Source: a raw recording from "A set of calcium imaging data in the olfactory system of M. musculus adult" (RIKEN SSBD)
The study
In vivo two-photon GCaMP imaging of the adult mouse olfactory system (sensory neuron cell bodies, their axon terminals in glomeruli, and mitral/tufted cells), comparing activity during nasal airflow and during odors at several dilutions.

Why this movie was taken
It is one trial of many in an odor series, not chosen for what it shows, and may be uneventful. The mouse is tracheotomized, with artificial sniffing, one cycle per 0.6 s (inferred). GCaMP3 reports calcium in mitral/tufted cells, probably their dendrites in glomeruli (inferred). Odor: ethyl hexanoate 1:100 (inferred from the file label), for 12 s. Stimulus times were not recorded; onset near 55 s is inferred from signal timing in sampled trials of the series, so the end would be near 67 s. Both panels show the same 441 x 24 µm strip, 0.66 µm per pixel, enlarged 3x. Top: fluorescence, fixed contrast, lightly smoothed. Bottom: dF/F against the mean of 48-53 s, blurred 4 µm; black no change, red +30%, yellow +80%, white +150% or more, blue -25%, cyan -50%. 274 frames, 0.102 s apart, each the mean of 3 scans, covering 48.0-75.8 s of an 81 s recording. Motion, bleaching and detector offset are uncorrected; no breathing trace exists.

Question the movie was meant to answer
Does calcium in this strip change around the odor period or with the sniff cycle, and if so where, when and in which direction?

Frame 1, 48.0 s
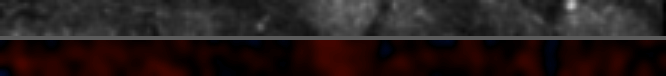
Mitral and tufted cells, the output neurons of the olfactory bulb, are at rest before the odor in this strip, with GCaMP3 reporting calcium probably in their apical dendritic tufts. Each principal cell normally sends its tuft into one glomerulus, where axons of sensory neurons expressing the same receptor release glutamate onto it. Periglomerular and granule cells add inhibition, so a glomerulus's output can rise or fall with odor. Airflow alone can also drive some sensory neurons, through mechanical sensitivity or traces of odor, and pace the bulb at the sniff rate; here the tracheotomy lets a pump set that rhythm, about one cycle per 0.6 s. The trial asks how ethyl hexanoate, expected near 55 s, changes this ongoing activity.

Resting fluorescence is uneven: a patch of neuropil about 50 µm across near mid-strip and another toward one end are brighter, probably parts of separate glomeruli, while the darker gaps could be their borders or vessels. The middle patch sits slightly above its own 48-53 s average, far below a strong response. That could be a sniff-phase rise in calcium, slow drift or noise; one frame cannot tell, and only repetition at the sniff interval would support the first.

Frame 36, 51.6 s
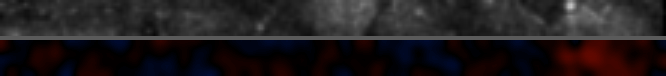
Before any odor is expected, mitral/tufted tufts already follow the airflow rhythm. Calcium in the bright patch near one end rises and falls about every 0.6 s, with successive peaks near 49.8, 50.3, 51.0 and 51.6 s. Its average swing is about ±5%, and the tallest peaks reach roughly +10%. The middle patch swings almost as much, about ±4-5%, while the rest of the strip moves about ±1-3%, all nearly in step.

The period matches the pump, so each puff of air probably drives sensory axons a little, by mechanical force or traces of odor; respiration-locked bulb activity without added odor is known from other work (PMC5179112). External tufted bursts and gap junctions could sharpen the shared rise within a glomerulus, but a free-running burst generator would not need to keep pump time. Tissue movement at this period is under 0.1 µm and the swings differ severalfold between patches, so movement or a strip-wide brightness change is an unlikely source, though small focus shifts cannot be excluded.

The middle patch's average also slips by about 3% between 48 and 52 s, which fits slow drift or bleaching.

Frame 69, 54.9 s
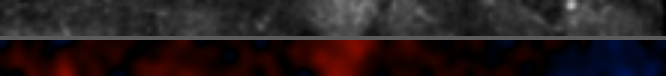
Mitral/tufted tufts in the middle patch abruptly gain calcium close to the expected odor onset. Through 54.8 s the patch keeps its small sniff-paced swings, a few percent either side of average, with peaks near 52.3, 53.5 and 54.7 s. At 54.9 s it stands near +12%, at a point in the cycle when it should be falling. Elsewhere the change is only a few percent, no larger than the ongoing rhythm, so the middle patch alone clearly breaks from its resting pattern.

The likeliest cause is the first odor-laden sniff making sensory axons release glutamate onto these tufts. An unusually large airflow-driven event is still possible, since the onset time was itself inferred from such signals; only persistence would separate them. Landmarks hold still and the end patch does not brighten, which argues against a strip-wide brightness shift.

The end patch keeps its own sniff-paced swings of about ±5% around a level two or three percent below its 48-53 s average. A shift that small fits slow drift and need not mean inhibition.

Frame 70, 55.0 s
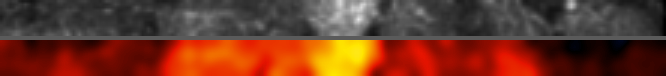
Mitral/tufted tufts in several neighbouring glomeruli are now driven almost together. Within about 0.1 s the middle patch climbs from under +30% to about +80%, while a roughly 100 µm stretch beside it, on the side away from the end patch, jumps from near baseline to about +40-50%. Tissue on the other side reaches about +30%, and the end patch only returns to around its average, so the drive is uneven.

This strengthens the odor reading: gap junctions and spilled glutamate mainly synchronize tufts within one glomerulus, so a shared sensory volley explains recruitment across many better than a local burst. Ethyl hexanoate at 1:100 is concentrated enough to activate receptors of differing sensitivity, which probably sets the graded strengths. The fairly abrupt edges of the responding stretches, with landmarks in place, suggest glomerular borders rather than movement. The middle patch's slight lead may reflect stronger or earlier input. A single strong airflow-driven event is not yet excluded.

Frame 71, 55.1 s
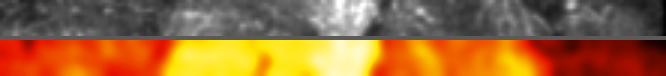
Mitral/tufted tufts go on loading calcium across nearly the whole strip, still probably within the one sniff that started the response. In 0.1 s the middle patch climbs from about +75-80% to roughly +125-130%, the 100 µm stretch beside it reaches about +85%, and the tissue on the middle patch's other side reaches about +50-60%. The far stretch, barely raised a frame ago, now joins at about +40%.

Only the middle patch, which stood out one frame earlier, clearly leads, as expected if its receptor is especially sensitive and fires its axons earliest and hardest. The weaker stretches seem to follow mainly because their responses are smaller; their steepest climb falls in the same 0.1 s as the adjoining stretch's. GCaMP3's slow, nonlinear rise also hides weak early calcium.

The end patch gains only about 10-15% beyond a sharp edge. Its sniff-paced swings before odor show its indicator can report rises there, so weak or late ethyl hexanoate input, or inhibition, is likelier than poor labelling. A small spot that lags inside the adjoining stretch may be a vessel or a border between two glomeruli.

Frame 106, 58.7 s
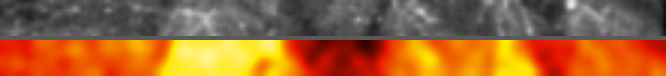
Two things now happen while the odor is presumably on: tufts pulse strongly with each sniff, and neighbouring glomeruli part ways. From the first peak near 55.3 s, calcium in the far stretch, the adjoining stretch and the tufts between the patches rises and falls every 0.6 s with a swing of roughly 20-30% from trough to peak, several times the pre-odor rhythm. Odor inhaled with each cycle probably drives their sensory axons in volleys.

The middle patch instead reaches +150% or more by 55.3 s, holds to 56.4 s, then collapses to about +45% by 57.5 s and +15-20% by 58.7 s, while the adjoining stretch still averages about +85%, exposing a sharp, probably glomerular, border. Fine structures stay in place, so focus loss is unlikely. Firing probably dropped steeply while GCaMP3 calcium decayed. Sensory axons that adapt or block at this concentration, or local inhibition, could each cause it; in other mice, glutamate input to tufts can become strongly adapting as odor concentration rises (PMC8059884). A uniform odor decline fits poorly.

The end patch corrects my weak-input reading: it climbs slowly but strongly, peaking near +125% around 56.8 s before falling to about +45%. Slower receptor recruitment or early inhibition could delay it. Pulses repeated over several sniffs strengthen the odor reading over a single airflow event.

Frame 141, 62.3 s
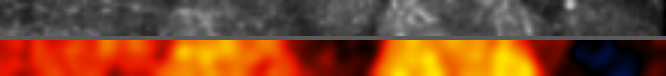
Mitral/tufted output is splitting into glomeruli that stop responding and glomeruli that keep pulsing with the sniffs, while the odor is presumably still on. The end patch falls from about +45% to +15-20% by 59.9 s, then settles a few percent below its average by 62.3 s. That slowing decline is probably calcium clearing and GCaMP3 decay after firing dropped. Its remaining pulses peak about 0.3 s after those of the far stretch, half a cycle late, although the two were in step before odor. Inhibition timed by active neighbours, or slower sensory input, could produce such a shift.

The middle patch drifts down to under +10% and has almost lost its sniff rhythm. Depolarization block of the tufts themselves now looks unlikely in both, since it should hold dendritic calcium up; loss of sensory drive or inhibition fits better.

Tufts between these two patches instead average about +55-65% and swing about ±11-14% with every sniff, which argues against a fading odor or shared adaptation. The adjoining stretch keeps pulsing too, while its average declines gradually from about +85% to +60%, as expected if its input partly adapts. The far stretch pulses around a steady +35-40%.

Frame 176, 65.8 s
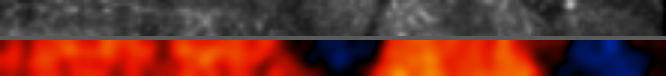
Mitral/tufted tufts in the glomeruli that are still active lose part of their calcium while odor is presumably present, yet keep pulsing with every sniff. The average between the patches slips from about +60-65% to +40-45% between 62.3 and 64.5 s and then steadies. The adjoining stretch declines similarly, to about +47%, while the far stretch stays near +35%. All three still swing by about ±10-12% per cycle, so odor evidently keeps reaching the nose; the decline probably reflects adapting sensory axons or growing inhibition in particular glomeruli.

The two patches that stopped responding sink below baseline, the middle one by about 3% and the end patch gradually by about 10%. Their sniff swings shrink to about ±1%, against ±4-5% before odor, so they have lost their airflow drive too. Suppression is therefore more plausible than I allowed: bleaching or slow drift could lower the average but would not silence the rhythm. Periglomerular inhibition driven by active neighbours is one candidate. Reduced release from the sensory axons is another; in other mice, suppressed tuft calcium nearly always came with suppressed glutamate input (PMC8059884).

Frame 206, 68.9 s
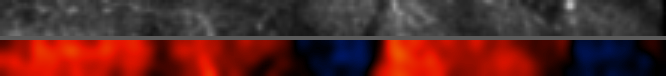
The odor drive evidently ends near 67 s, because the strong sniff-paced pulses stop across the strip within one cycle. The last full pulse peaks at about 66.6 s; the next, near 67.2 s, is small. The far stretch's swing falls from about ±11% to ±4-5% and its average from about +37% to +26%. Sensory axons have probably lost most of their odor-driven volleys, leaving the weaker rhythm that airflow or residual odor can sustain.

Glomeruli then run down at different speeds. The adjoining stretch drops to about +27% by 67.5 s and +20% by 68.9 s. Tufts beside the end patch fall at once, from about +47% to +30% and then +20%, while those beside the middle patch hold near +40% until about 68.7 s. The far stretch still holds about +25-30%, so lingering odor or continued firing probably sustains some glomeruli.

One thin process in the adjoining stretch becomes clearer from 67.9 s while its surroundings dim. It may be a dendrite still active, but its changed outline makes a local focus shift equally plausible.

Both suppressed patches remain below baseline. The end patch is at its lowest, about -11%, near 67.5 s and has only begun to climb by 68.9 s.

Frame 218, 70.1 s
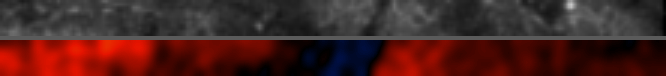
Tufts in the end patch regain calcium, one sniff-paced pulse at a time, as most of the remaining odor response runs down. From about 8% below its average at 69.0 s, the patch peaks slightly above average at 69.4 s, dips to -3%, then peaks near +10% at 70.0 s. Return of both level and rhythm favours suppression lifting after the odor over bleaching, which would do neither. The pulses match the pump's interval, so renewed airflow-driven sensory input is likelier than a free-running burst.

These peaks come about a quarter of a second after those of the far stretch, and the adjoining stretch's remaining pulses are similarly late. Glomeruli sharing one airflow rhythm thus now respond at different times in the cycle, perhaps because recent odor drive altered their balance of excitation and inhibition.

Tufts between the patches decline meanwhile, from about +35% to +15-20% beside the middle patch and to about +10% nearer the end patch. Less excitation of shared periglomerular circuits could therefore be releasing the end patch, though timing alone cannot show that link. The middle patch stays about 5% below average, so any release is not uniform.

The far stretch still averages about +27%, pulsing with each sniff. The thin process fades into its surroundings by about 69.7 s, which fits either a dendrite clearing calcium or a passing focus shift.

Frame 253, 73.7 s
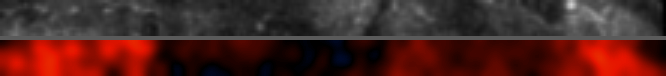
Tufts in the end patch go beyond recovery into a train of sniff-paced calcium pulses. Peaks grow from about +20% at 70.5 s to +28% at 71.1 s and +32% at 71.7 s, then repeat near +30% about every 0.6 s, with troughs well above the pre-odor level. The average settles near +22% and the swing, about ±7%, slightly exceeds the pre-odor rhythm, so lifting of suppression alone no longer explains it.

The peaks fall about 0.24 s after those of the far stretch, whereas before odor the two rose together. Airflow or residual odor therefore probably still times the pulses, arriving at a glomerulus whose excitability or inhibition has changed. In awake mice, glomeruli suppressed during odor can become active after it, perhaps through release of odor-evoked inhibition (PMC13066794). Fading odor that still excites sensory axons but recruits less inhibition is an alternative. The upper outer corner stays near baseline and the two stretches pulse out of step, making focus drift or a shared brightness change unlikely.

The middle patch creeps back to about its average, weakly supporting relief from inhibition there too. The adjoining stretch falls to about +5%, and the tufts between the patches slip to about +6-10%. The far stretch still averages about +25% up to its sharp border, so its glomeruli probably keep receiving drive well after the odor ended.

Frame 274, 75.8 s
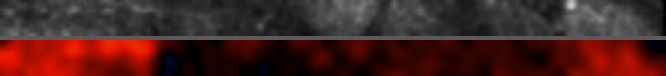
Tufts in the end patch begin to lose their post-odor calcium while still pulsing with the sniffs. Peaks near +30% at 74.2 and 74.7 s give way to about +23% at 75.3-75.4 s, and successive troughs deepen from about +17% to +13% and +10-12%. The average thus slips from about +21% to +17%, as expected if leftover sensory drive or a rebound in excitability is fading.

The interval continues the 0.6 s rhythm that has paced this patch since it recovered, so sniff-driven input is better supported than intrinsic tufted cell bursting. Deepening troughs within that rhythm need no focus shift. The far stretch pulses at the same interval but peaks as the end patch nears its trough, which excludes a strip-wide brightness change and shows that neighbouring glomeruli keep different timing within the cycle.

The far stretch still averages about +23-25%, nearly nine seconds after the odor drive ended. Lingering odor or persistent local excitation could sustain it, though slow drift could add to it. The middle patch has returned to its average or a few percent above, with a small sniff rhythm again, completing a recovery consistent with suppression lifting. The adjoining stretch is back near baseline and the tufts between the patches keep only about +5-7%.

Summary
Mitral and tufted cells collect odor input through dendritic tufts in glomeruli, where sensory axons excite them and periglomerular cells restrain them. GCaMP3 reports the resulting calcium, here probably in those tufts. Before odor, tufts already followed the airflow: calcium swung every 0.6 s, by about ±5% in the end and middle patches and ±1-3% elsewhere, nearly in step. At 54.9-55.1 s the middle patch, then almost together the rest of the strip, gained calcium, as expected from a shared sensory volley. The end patch climbed more slowly, peaking near +125% around 56.8 s.

The glomeruli then diverged. The middle patch collapsed from +150% or more to about +15-20% by 58.7 s, the end patch by about 60 s; both later sank below baseline and almost lost their sniff rhythm. The far stretch, the adjoining stretch and the tufts between the patches kept pulsing with every sniff, by about ±10-15%, until the pulses shrank abruptly near 67 s. The end patch then recovered from about 69 s into sniff-paced pulses peaking near +30%. The far stretch still averaged about +23% at 75.8 s.

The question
Yes, calcium changes around the odor period and with the sniff cycle. Most of the strip rises at 54.9-55.1 s, strongest in the middle patch, and the strong pulses stop near 67 s, which matches a 12 s odor. Direction differs by place: by 62.3 s the middle and end patches have stopped responding while their neighbours continue; by 67.5 s they lie about 5% and 11% below baseline; by 75.8 s the middle patch is back near average and the end patch is above it. Three repeat trials show the same onset within about 0.2 s and the same sequence, so a chance burst is very unlikely, although no blank trial was available. A 0.6 s rhythm is clear before, during and after odor, and odor enlarges it about fivefold in the far and adjoining stretches. Movement at that period is under 0.1 µm, too small and too constant to explain this. Without a breathing trace, the moment of inhalation within each cycle remains unknown.

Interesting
1. Sniff timing shifts between glomeruli. The end patch pulses in step with the far stretch before odor, about 0.3 s later as its odor response decays, and 0.24 s later after odor; the adjoining stretch also becomes late after odor. The repeat trials agree, so I am confident of the shift but not its cause. Odor input, adaptation and sniff-timed inhibition could each produce it. A breathing trace, clean-air trials and imaging axon terminals and tufts together would separate these.

2. Neighbouring glomeruli share an onset but differ in duration, and two end up suppressed. The lost sniff rhythm argues for real suppression over bleaching. Inhibition is possible, but so is reduced sensory release: in other mice, tuft suppression nearly always came with suppressed glutamate input (PMC8059884). Glutamate imaging with GABA receptors blocked locally would test it.

3. The end patch is active after odor and the far stretch stays raised nearly nine seconds past it, in every trial compared. Other mice show post-odor activity in glomeruli suppressed during odor (PMC13066794). Lingering odor or persistent excitation could also explain it, and slow drift may add. A photoionization detector, longer recordings and several dilutions would help.

